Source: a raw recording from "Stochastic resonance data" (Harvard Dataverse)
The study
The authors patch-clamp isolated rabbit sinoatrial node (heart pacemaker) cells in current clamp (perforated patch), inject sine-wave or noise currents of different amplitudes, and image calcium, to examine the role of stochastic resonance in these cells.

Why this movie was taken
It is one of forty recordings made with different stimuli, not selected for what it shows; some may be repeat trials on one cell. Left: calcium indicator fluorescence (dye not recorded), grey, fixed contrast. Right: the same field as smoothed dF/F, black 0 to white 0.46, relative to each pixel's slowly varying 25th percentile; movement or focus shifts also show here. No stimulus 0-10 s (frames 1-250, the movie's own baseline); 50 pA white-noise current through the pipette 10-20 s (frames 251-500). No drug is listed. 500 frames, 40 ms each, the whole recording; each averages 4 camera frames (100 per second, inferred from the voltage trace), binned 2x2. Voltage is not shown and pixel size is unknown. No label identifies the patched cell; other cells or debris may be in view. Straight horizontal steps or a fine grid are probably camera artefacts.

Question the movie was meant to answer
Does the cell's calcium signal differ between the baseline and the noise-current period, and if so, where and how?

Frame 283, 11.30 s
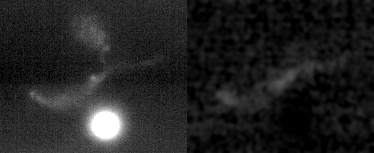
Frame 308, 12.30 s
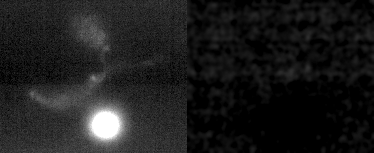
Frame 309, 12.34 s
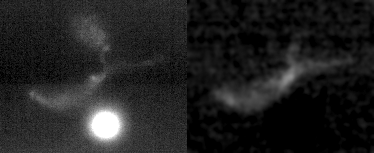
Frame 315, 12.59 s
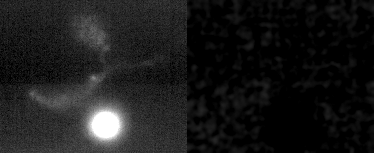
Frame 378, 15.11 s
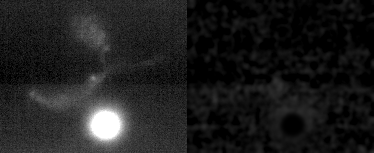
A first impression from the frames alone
Noise current coincides with a change from local calcium release to repeated whole-cell calcium rises. The frames show one broad rise in 10 s of baseline (0.88 s). From about 0.6 s after current onset there are about ten clear ones plus weaker ones. Baseline events are mostly confined to the middle and adjoining arm, while noise-period events include arm, middle, process and neck within a frame or two. Known physiology makes depolarisation opening L-type channels, with ryanodine-receptor amplification, a likely route. It is inference that noise carried a quiet but excitable cell toward threshold. Baseline activity was already rising near 8 s, and there is no recovery period.

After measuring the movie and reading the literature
Injected noise sets calcium timing in pacemaker cells
When a fluctuating current was injected into a quiet heart pacemaker cell, its small patchy calcium flickers gave way to many brief rises across the whole cell, and in two of five other recordings the rises came at many of the same moments, which suggests that the current set their timing.

The test that would settle cause, aligning calcium with voltage and injected current, cannot be run: neither is in the files, and this recording has no recovery period. What follows concerns one cell, plus five comparison movies.

The first reader's observation holds. Recording 588 shows 11 calcium rises above 5% dF/F during ten seconds of noise current, against 1 in the ten seconds before. The margin depends on threshold, falling to 17 against 10 when the faintest peaks count. Twelve of 16 noise-period peaks are clear in all five regions. Most are small, 4-16%; one at 18.72 s reaches 71%. By size, the cell responds many times below full excitation and fires fully once; without voltage that is inference.

The change from local to whole-cell needs care, because larger signals correlate better anyway: shrunk noise traces look as unsynchronised as baseline (0.24). After correction for pixel noise, regional synchrony still rises from 0.49 to 0.92. Baseline is thus partly coordinated, and its largest event involved the whole cell.

For cause, other recordings offer a substitute. If one noise sequence was reused, cells should respond at the same moments. In 2 of 5 movies they do: 609 and 606 match 588 under noise (r 0.63 and 0.59; shift maxima 0.21 and 0.25), with 12 and 9 of 16 event times shared within 40 ms. Three results go against a general rule. 577, at the same listed 50 pA, does not match; 602 and 607 are not established; and 2 of 15 baseline pairs pass p<0.05, so the borderline values mean little. Sizes of shared events in 588 and 609 are unrelated.

Could processing have made this? Frames average 4 or 16 camera frames, which limits timing to 40 ms but cannot create agreement between separate recordings. Each movie is the whole recording. The dF/F display was not used for the traces, only to outline cells, and independently drawn boxes agree. Background far from the cell in 609 and 606 does follow 588, but this is 1.4-1.8% light spill from those cells, decaying with distance; with the cell regressed out it vanishes. Background in 588 does not match.

So the current most likely drives the events in 588. The route through L-type channels and ryanodine receptors is untested.

The main finding belongs to the source paper: noise enlarges subthreshold voltage and calcium signals in dormant rabbit node cells and brings them to fire (PMC13174630). What I did not find there, with figures and supplement unseen, is shared timing between cells. In neurons such reproducibility is well known. The remaining addition is modest and rests on three recordings.

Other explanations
1. Spontaneous drift into activity. Against: no build-up of SD or synchrony before 10 s, and timing shared with 609 and 606 under noise only. About 0.05 as main cause; one cell without recovery cannot exclude a contribution.
2. Optical, camera, motion or processing artefact. Background far from the cell in 609 and 606 does correlate with 588 (0.33 and 0.54), which counts against a clean control. A check shows it is light spilled from those cells: 1.4-1.8% of the cell signal, falling with distance, present before the current too, and gone when the cell is regressed out (0.07 and 0.08). Regressing background out of the cells lowers the match to 0.54 (609) and 0.27 (606), both still above shift maxima (0.19, 0.21). 588's own background does not match (0.06, 0.04). 0.01.
3. Local-to-global change is only better signal-to-noise. Right for raw correlations; after correction 0.49 vs 0.92 remains. 0.07.
4. Voltage-driven calcium entry without store release: not separable here, about 0.3.
5. Small events are small action potentials: possible, since the paper says noise-triggered action potentials vary in size; about 0.25.
6. Chance coincidence. Very unlikely for 609 and 606; for 607, 577 and 602, chance, a different sequence or the cell's own rhythm could all hold.

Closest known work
Nearest: PMC13174630 (opened, source paper): same cells, stimulus type and conclusion. Left over as new: shared event timing in 3 recordings (588, 609, 606), not found in the parts read.
PMC8063038 (opened, abstract and introduction passages): dormant guinea-pig node cells; beta-adrenergic stimulation makes small disorganised releases larger and synchronised before firing. Same transition, drug instead of current.
PMC5834212 (opened, passages): identical frozen noise gives strikingly reproducible events in thalamic neurons, with between-cell reliability in a supplement. Same timing principle; neurons, voltage.
PMC3475656 (opened, passages): reliable spike times in cortical neurons given one frozen waveform. Same principle, neurons.
PMC9780451, PMC8997967 (not opened; abstracts): dormant-cell community model; Cav1.3 and awakening of dormant cells. Background only.

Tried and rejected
Raw regional correlation as proof of local-to-global change: depends on signal-to-noise, replaced by split-half correction; its first noise value (0.94) had leakage from the giant event, redone as 0.92. Amplitude correlation at shared events: none. 577: not matched (5 of 16 within 40 ms, 2.2 expected, p 0.055). 602: correlation not matched (0.11), yet 8 of 16 coincidences within 40 ms (3.8 expected, p 0.004) but not within 80 ms (p 0.13); with 30 regular beats and many tests I treat it as unestablished. 607: p 0.02-0.13 depending on threshold and tolerance; unestablished. The coincidence loop that failed at 577 in a check was completed in a check. Far background in 609 and 606 failed as a clean control and was explained as spill-over light. Build-up near 8 s: mostly halo.

